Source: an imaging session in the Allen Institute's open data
# Inhibitory neurons in visual cortex hold on to a motionless picture

A picture that stops changing might be expected to fade from visual cortex within seconds, and inhibitory neurons might be expected to care little about its details. In this mouse neither expectation held. After a pattern of stripes had been on the screen for half a minute, the inhibitory cells of primary visual cortex still signalled which pattern it was. More than half of them distinguished between two gratings of the same orientation, which should differ only in where the light and dark stripes fell. Those preferences formed a rough map across the cortex.

The animal added an experiment of her own. She worked for water for 25 minutes, then gave up while the pictures kept changing. The cells' first response to each change stayed the same, and so did their record of the picture. What differed was the next few seconds, which held a wave of lick-related activity while she worked and a lull after she quit.

## The circuit and the experiment

Cortical inhibitory neurons come in several families. Parvalbumin cells inhibit the bodies of excitatory pyramidal cells, and somatostatin cells inhibit their dendrites. VIP cells mainly inhibit other inhibitory cells. Layer 1, just under the surface, has its own inhibitory cells among fibres arriving from distant brain regions. In this four-month-old female, the calcium indicator jGCaMP8s was directed to all inhibitory neurons, so the families are mixed and cannot be told apart.

Eight planes, 38 to 302 µm deep and 400 µm wide, were imaged 9.5 times a second for an hour. They run from layer 1 to about the bottom of layer 2/3. The account rests on 384 cell bodies with clear signals, leaving out those seen twice in neighbouring planes and those at the image border, where slow drift can mimic a change in activity. Activity is given as ΔF/F, the percentage by which fluorescence exceeds a cell's baseline, and differences are given in points on that scale.

The mouse was at an early stage of learning to report visual changes. In the published protocol for this stage, a stationary grating stays on the screen with no blank periods (Groblewski and colleagues, 2020, Frontiers in Behavioral Neuroscience). It turned by a right angle at unpredictable times, 290 times in all. A lick within a second earned water, and a premature lick postponed the change. There were four gratings, at 0°, 90°, 180° and 270°. Gratings half a turn apart have the same orientation. The pictures were not kept with the recording, so I assume that they differ in phase, meaning the position of their stripes.

For the first 25 minutes she answered 68 of 73 changes, with a median delay of 0.42 s. She was impulsive, spoiling 359 of 446 trials with early licks and answering 5 of 9 sham changes. Even so, her background licking would have caught only about 32% of real changes. After taking 0.7 ml of water she stopped. She answered 6 of the next 195 changes and made no prompt lick for 15 of 17 free drops. She fidgeted often but hardly ran, exceeding 5 cm/s for 0.3% of the hour.

## The cells keep signalling the grating for as long as it stays

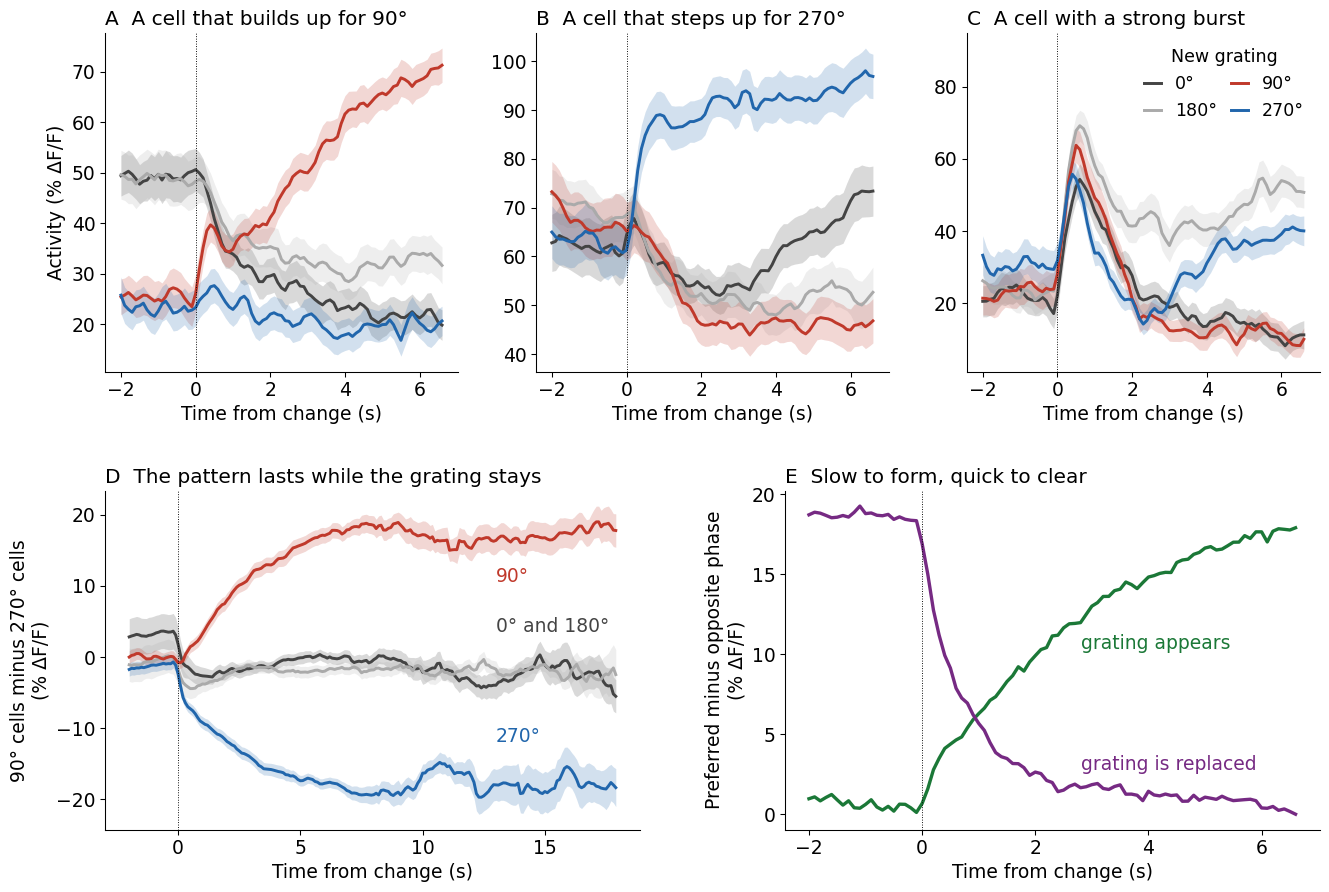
Between 3.5 and 6.5 s after a change, well after the initial response, 311 of the 384 cells (81%) were more active for some gratings than others. This count allows for body movement and time in the session. Shuffled grating labels gave less than one selective cell on average in each comparison. Orientation mattered to 229 cells. The difference between 90° and 270° mattered to 214, by a median of 14 points. Panels A to C show three clear examples, with shading for standard errors. The first cell climbs steadily under 90° and ignores 270°, while the second steps up under 270° and falls under 90°.

Together the cells identified which of the four gratings was showing in 91% of 289 presentations, judged on trials not used to learn their preferences. Chance is 25%. The same pattern of activity identified 38 of 40 gratings that were still on the screen after 15 to 18 s, and all 13 that lasted beyond 30 s, although she licked repeatedly during 12 of those. The separation between 90° cells and 270° cells reached a plateau and stayed there (panel D).

Body movement did not create this signal. Accuracy was 94% in the 98 presentations with no licks and a nearly motionless wheel. Nor did it come from the glow of surrounding fibres, called neuropil: with that glow subtracted in full, 210 cells still separated 90° from 270°. The signal did not need the task either. Accuracy was 85% while the mouse worked and 93% after she quit, and the cells' preferences between 90° and 270° were similar in the two periods (correlation 0.75).

Other work shows that parvalbumin cells, though broadly tuned, differ from their neighbours. They strongly inhibit the pyramidal cells that excite them strongly and share their preferences (Znamenskiy and colleagues, 2024, Neuron). The likely explanation here is that particular groups of excitatory cells stay active under each grating and keep their inhibitory partners active too. Tiny eye movements could help by refreshing the retinal image, but eye position was not available.

## The pattern forms slowly, and the next change quickly blurs it

The difference between a cell's preferred phase and the opposite one took 1.8 s to reach half its eventual size (95% interval 1.5 to 2.1 s). When the grating was replaced, the difference halved in 0.5 s (panel E). Cells varied widely. Of the 71 most selective for phase, 15 got halfway in under a second and 34 took more than two.

Some of the slowness belongs to calcium, which accumulates during steady firing. Between 0.5 and 1 s the fluorescence difference stood at 27% of its eventual size, whereas estimated firing had reached 40 to 75%, depending on how fast calcium is assumed to clear. Real growth in firing is also plausible, because parvalbumin cells, VIP cells and some somatostatin cells strengthen their responses over ten seconds of a drifting grating (Heintz and colleagues, 2022, Nature Communications).

The quick collapse came mainly from quiet cells catching up. Half a second after the change, cells that had been seeing their preferred phase had barely fallen, from 42% to 41%, and they needed 1.2 s to fall halfway. Cells that had been seeing the opposite phase had jumped from 23% to 31%. Cells that are already active may answer a new picture weakly because their inputs have adapted, or their indicator may be nearer saturation.

## One orientation dominates, and phase is laid out across the cortex

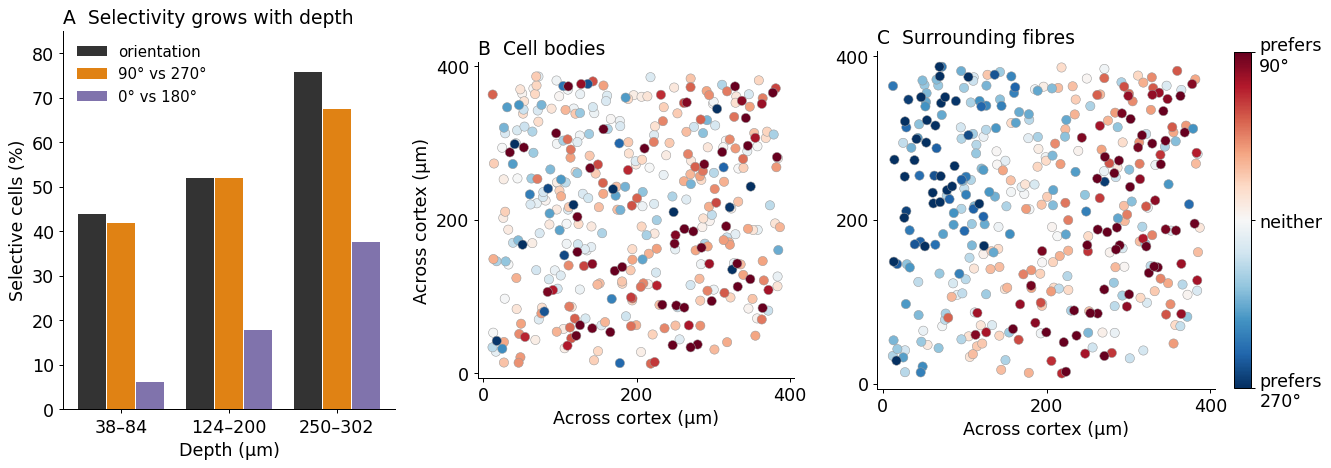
The two orientations were treated very unequally. Of the 229 cells with an orientation preference, 206 favoured the 90°/270° stripes. Mean sustained activity was 30% under 90°, 25% under 270° and 21% under the other two. The mouse moved about equally under both orientations and detected changes to both, scoring 36 of 37 and 32 of 36.

Phase selectivity was lopsided in the same direction. Against the 214 cells that separated 90° from 270°, only 88 separated 0° from 180°. The population told the first pair apart in 98% of presentations and the second in 83%. Every kind of selectivity was most common in the deepest cells (panel A). For example, 68% of cells at 250 to 302 µm separated 90° from 270°, against 42% of those at 38 to 84 µm.

Preference between these two gratings also depended on where a cell sat (panel B). In the third of the population at one side of the field, 23 cells preferred 90° and 29 preferred 270°. At the other side the counts were 73 and 10. The gradient was modest (correlation with position 0.28, p < 0.001 against shuffled positions), and a third of selective neighbours within 50 µm had opposite preferences. The neuropil, which averages over many inhibitory fibres, showed a far smoother gradient relative to its field-wide mean (0.67; panel C). It ran in roughly the same direction in all eight planes. The gradient among cell bodies survived full subtraction of the neuropil (0.25). Their orientation preferences showed no such gradient.

The probable cause is the cortical map of visual space. Cells on opposite sides of the field look at slightly different parts of the screen, so a stationary grating puts different parts of a stripe in front of them. On this reading the inhibitory network carries a blurred imprint of the stripes, with much individual variation on top. Preference between 0° and 180° formed a weaker gradient (0.21). It ran about 50° from the first, an estimate too uncertain to confirm or exclude the right angle that this idea predicts.

The imbalance between orientations is harder to explain. Head-fixed mice move their eyes mainly horizontally (Meyer and colleagues, 2020, Current Biology). If the 0°/180° stripes were vertical, as I suspect, such movements would scramble their phase on the retina while sparing the horizontal ones. One indirect check gave no support: licks, which might be accompanied by eye movements, did not excite the most visual cells reliably more under those stripes. The imaged patch may simply have faced a favourable part of one pair of gratings.

## A change brings a brief burst and then a lull

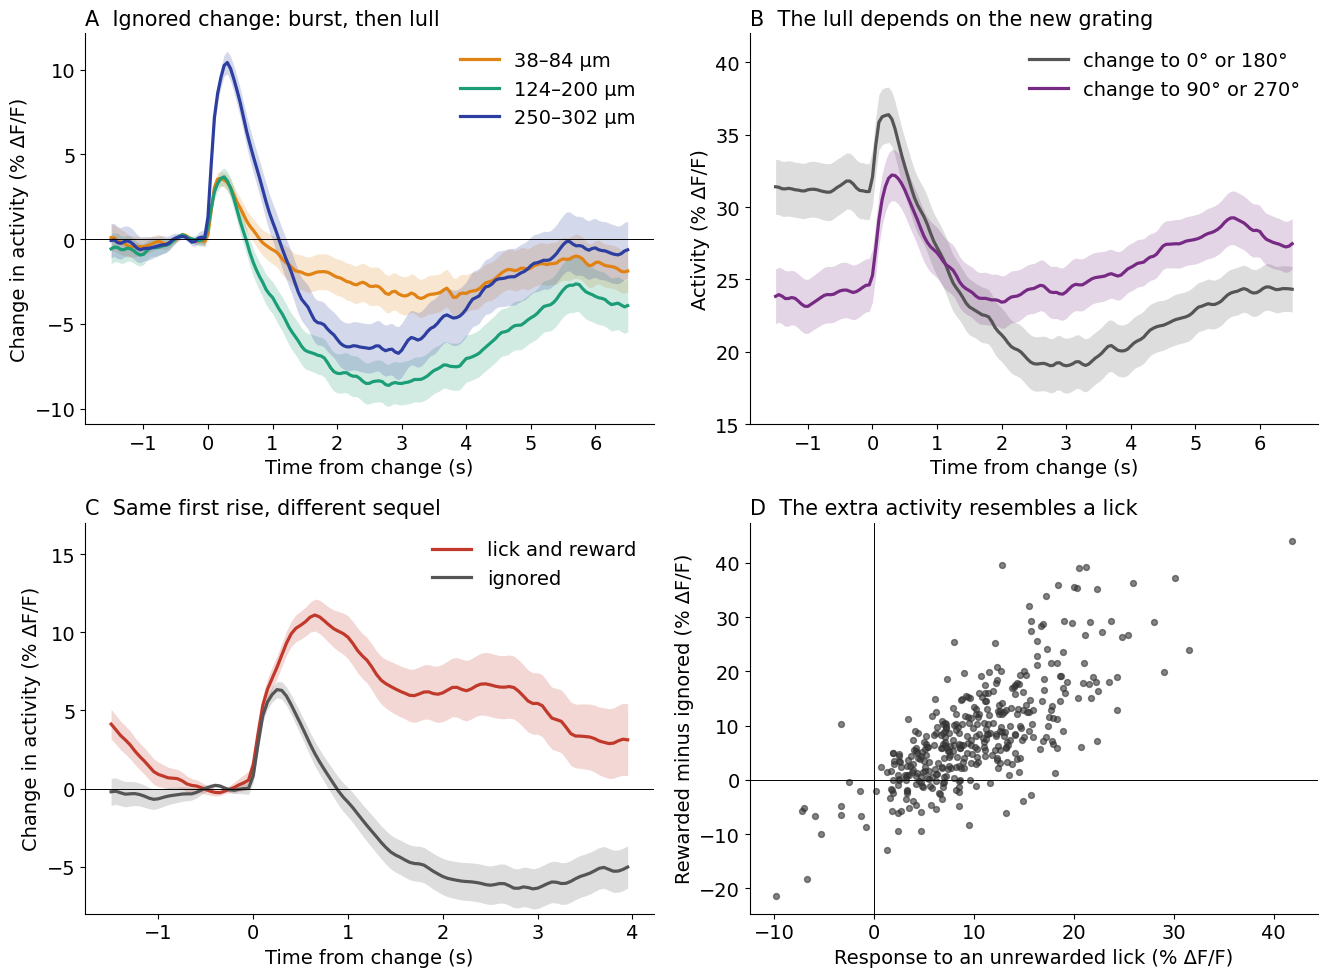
The 187 changes that the mouse ignored without any licking show what a new picture does in the absence of a report. Activity began to rise within about 60 ms and peaked near 0.3 s. Half of all cells were significantly excited, and the burst was strongly weighted to depth (panel A). It involved 71% of cells at 250 to 302 µm, and 84% in the deepest plane, against about 36% of the shallower cells.

Some cells consistently rose faster than others. Among 144 strong responders, the median time to half of the peak was about 0.1 s, and the central 80% spanned 0.13 s, little more than one imaging frame. The order agreed between separate halves of the trials (rank correlation 0.81) but was unrelated to depth. Deep cells were therefore recruited more often without being detectably earlier. Their stronger burst would fit their position near layer 4, where most visual input arrives.

By 0.9 s the population had, on average, fallen below its starting level. It reached a trough 6 points down at nearly 3 s and had mostly recovered by 5.5 s. In this lull 264 cells were suppressed and only 22 remained excited. It was most widespread at 124 to 200 µm, where 88% of cells were suppressed. It was just as deep when the wheel was still, and it appeared in raw fluorescence too.

The average hides two different cases (panel B). When the favoured 90°/270° stripes gave way to the others, activity fell 12 points and about three quarters of cells were suppressed. After the opposite change it merely returned to its starting level, with about as many cells excited as suppressed. In both cases it then climbed about 4 points by 6 s.

The lull is therefore probably, in large part, the gap between the loss of the old pattern and the slow growth of the new one. That may not be the whole explanation, since 46 of the 73 cells with no detectable grating preference were also suppressed. VIP cells are common at the middle depths and are known to be suppressed by high-contrast drifting gratings (Millman and colleagues, 2020, eLife), so they may contribute.

When the next change was late, activity kept climbing. In 25 long, lick-free waits after the mouse had quit, it rose from 25% at 4 to 7 s to 32% at 11 to 14 s, partly with increased fidgeting. That was not reliably above the 26% on which ordinary changes arrived, so slow recovery from the lull may be enough to explain it. Six other waits included licks, and in those it leapt from 15% to 57%. During long waits in the working period, which her licking prolonged, it fell from 20% to 15%.

## Working for water adds a lick signal to an unchanged first response

Between 0.1 and 0.2 s after a change, the population rose by 5.9 points on rewarded trials and 5.4 on ignored ones (panel C). The difference, 0.5 with a standard error of 0.9, is negligible. The mouse's failure to respond was evidently not a failure of the change to reach these cells.

The responses then parted. Between 0.4 and 1 s, the rise on rewarded trials was 8 points larger, and activity stayed above its starting level. Those trials began lower, at 19% against 28%, but 6 of the 8 points remained after allowing for that. The extra activity could be mistaken for a signal of detection or reward, but her premature licks suggest something simpler. Across 217 unrewarded licks made well away from any change, 348 cells (91%) were excited and 11 were suppressed. The mean rise, about 10 points, was larger than the population's peak response to an ignored change. It began about 0.3 s before the tongue touched the spout, as the wheel started to jolt.

The cells most excited by these fruitless licks were the ones that gained most on rewarded trials (correlation 0.73; panel D, one dot per cell). The gain was only weakly related to a cell's visual response (0.19). Most of the early difference therefore probably reflects the act of responding, carried by motor or arousal inputs, or by the visual consequences of moving. A separate reward signal remains possible, particularly later in the trial. Rewarded and ignored changes also came from different parts of the hour, so thirst, time and engagement are entangled.

## Superficial cells flare, deep cells fluctuate, and both follow the body

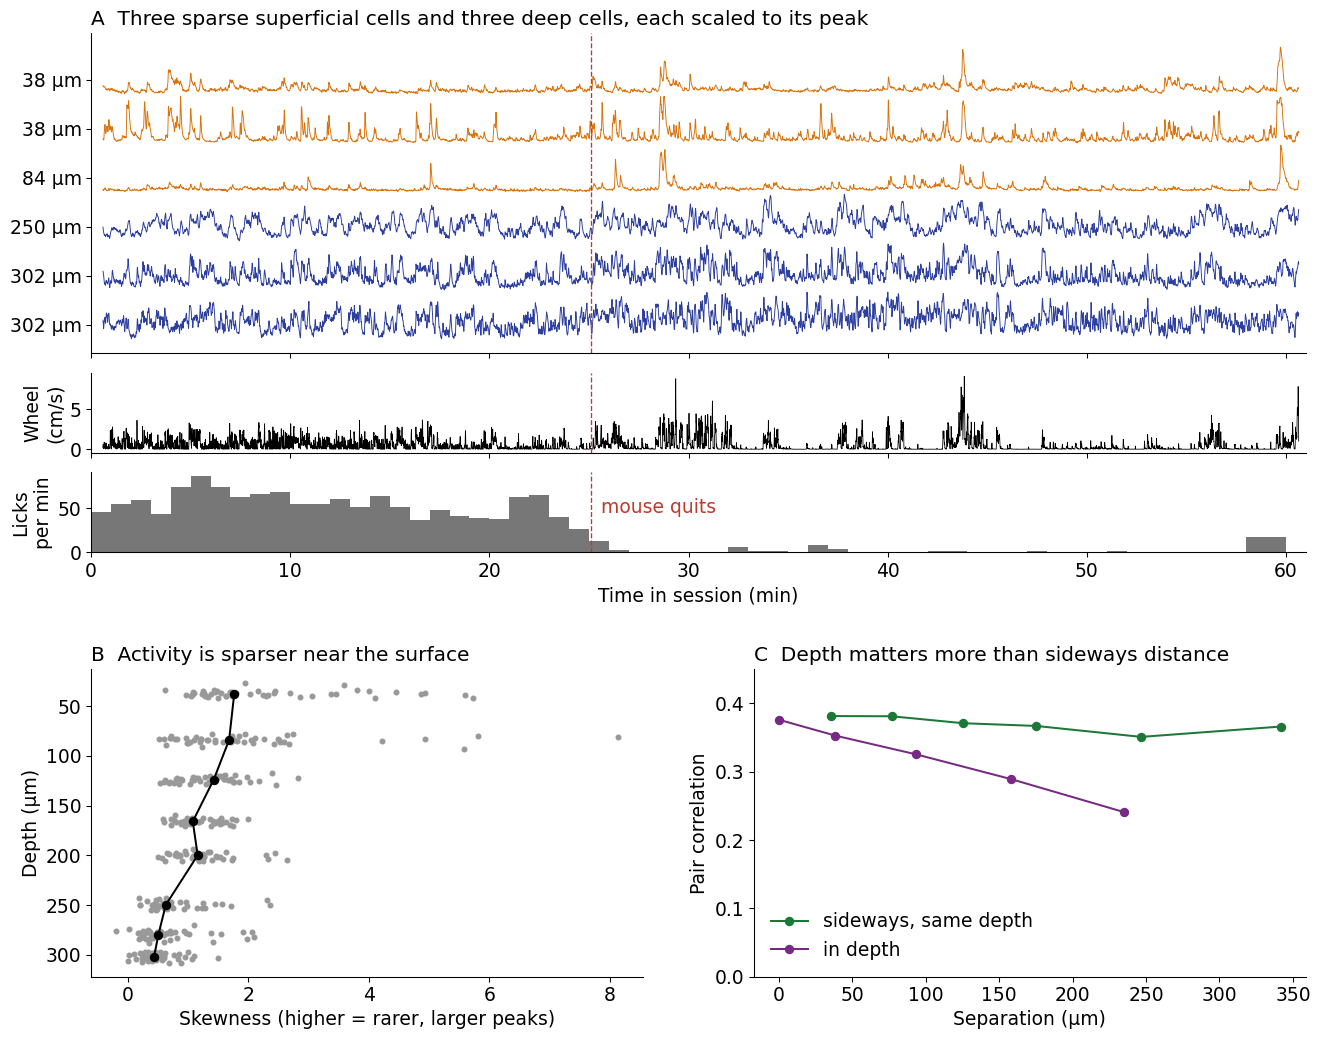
Reliable as the grating signal was, it made up a small share of what the cells did. Wheel movement and licking predicted 19% of the median cell's variance in held-out data, while the gratings and their timing predicted 5%. The visual share grew from 1% in the top two planes to 9% in the bottom three. After the mouse quit, 318 cells rose with her fidgeting and only 19 fell. Locomotion is known to excite parvalbumin, somatostatin and VIP cells during visual stimulation (Pakan and colleagues, 2016, eLife). Here very small movements went with the same broad recruitment.

The style of activity changed with depth (panels A and B). Deep cells fluctuated continuously, whereas some superficial cells stayed low for minutes and then flared. Median skewness, which measures how much rare peaks dominate a trace, fell from 1.7 in the top two planes to 0.5 in the bottom three. The difference held among the cells with the cleanest signals. In eight episodes, lasting from about 1 to 18 s, more than a quarter of the 98 superficial cells, and at most 54%, were simultaneously three standard deviations above their means. These surges reached every depth. Activity stood about 70 points above its mean in superficial cells, 65 at middle depths and 33 in deep cells, and the wheel moved over three times as much as usual. My guess is that they mark arousal, delivered partly by the long-range and neuromodulatory fibres of layer 1.

Fluctuations that remained after removing the average visual response were widely shared, with a mean correlation of 0.31 between pairs of cells. Sideways distance hardly mattered: the correlation was 0.38 for neighbours within 50 µm and 0.37 for cells over 300 µm apart in the same plane. Across 200 µm or more of depth it fell to 0.24 (panel C). This fits inputs that spread widely within a layer, or a mix of cell families that changes with depth.

## What this session adds

In this one patch of cortex, inhibitory cells carried a brief signal that the picture had changed, a lasting signal of which picture was present, and a larger shared signal tied to the animal's movements. The first two continued after she lost interest. The lasting signal is the surprise, because it means that the inhibition reaching pyramidal cells could stay specific to a stationary scene for tens of seconds. Such inhibition might hold down responses to what is already there and so help the next change stand out. That is a conjecture. Excitatory cells were not recorded, and a single session cannot show whether training produced the pattern or whether an untrained mouse would have it too.

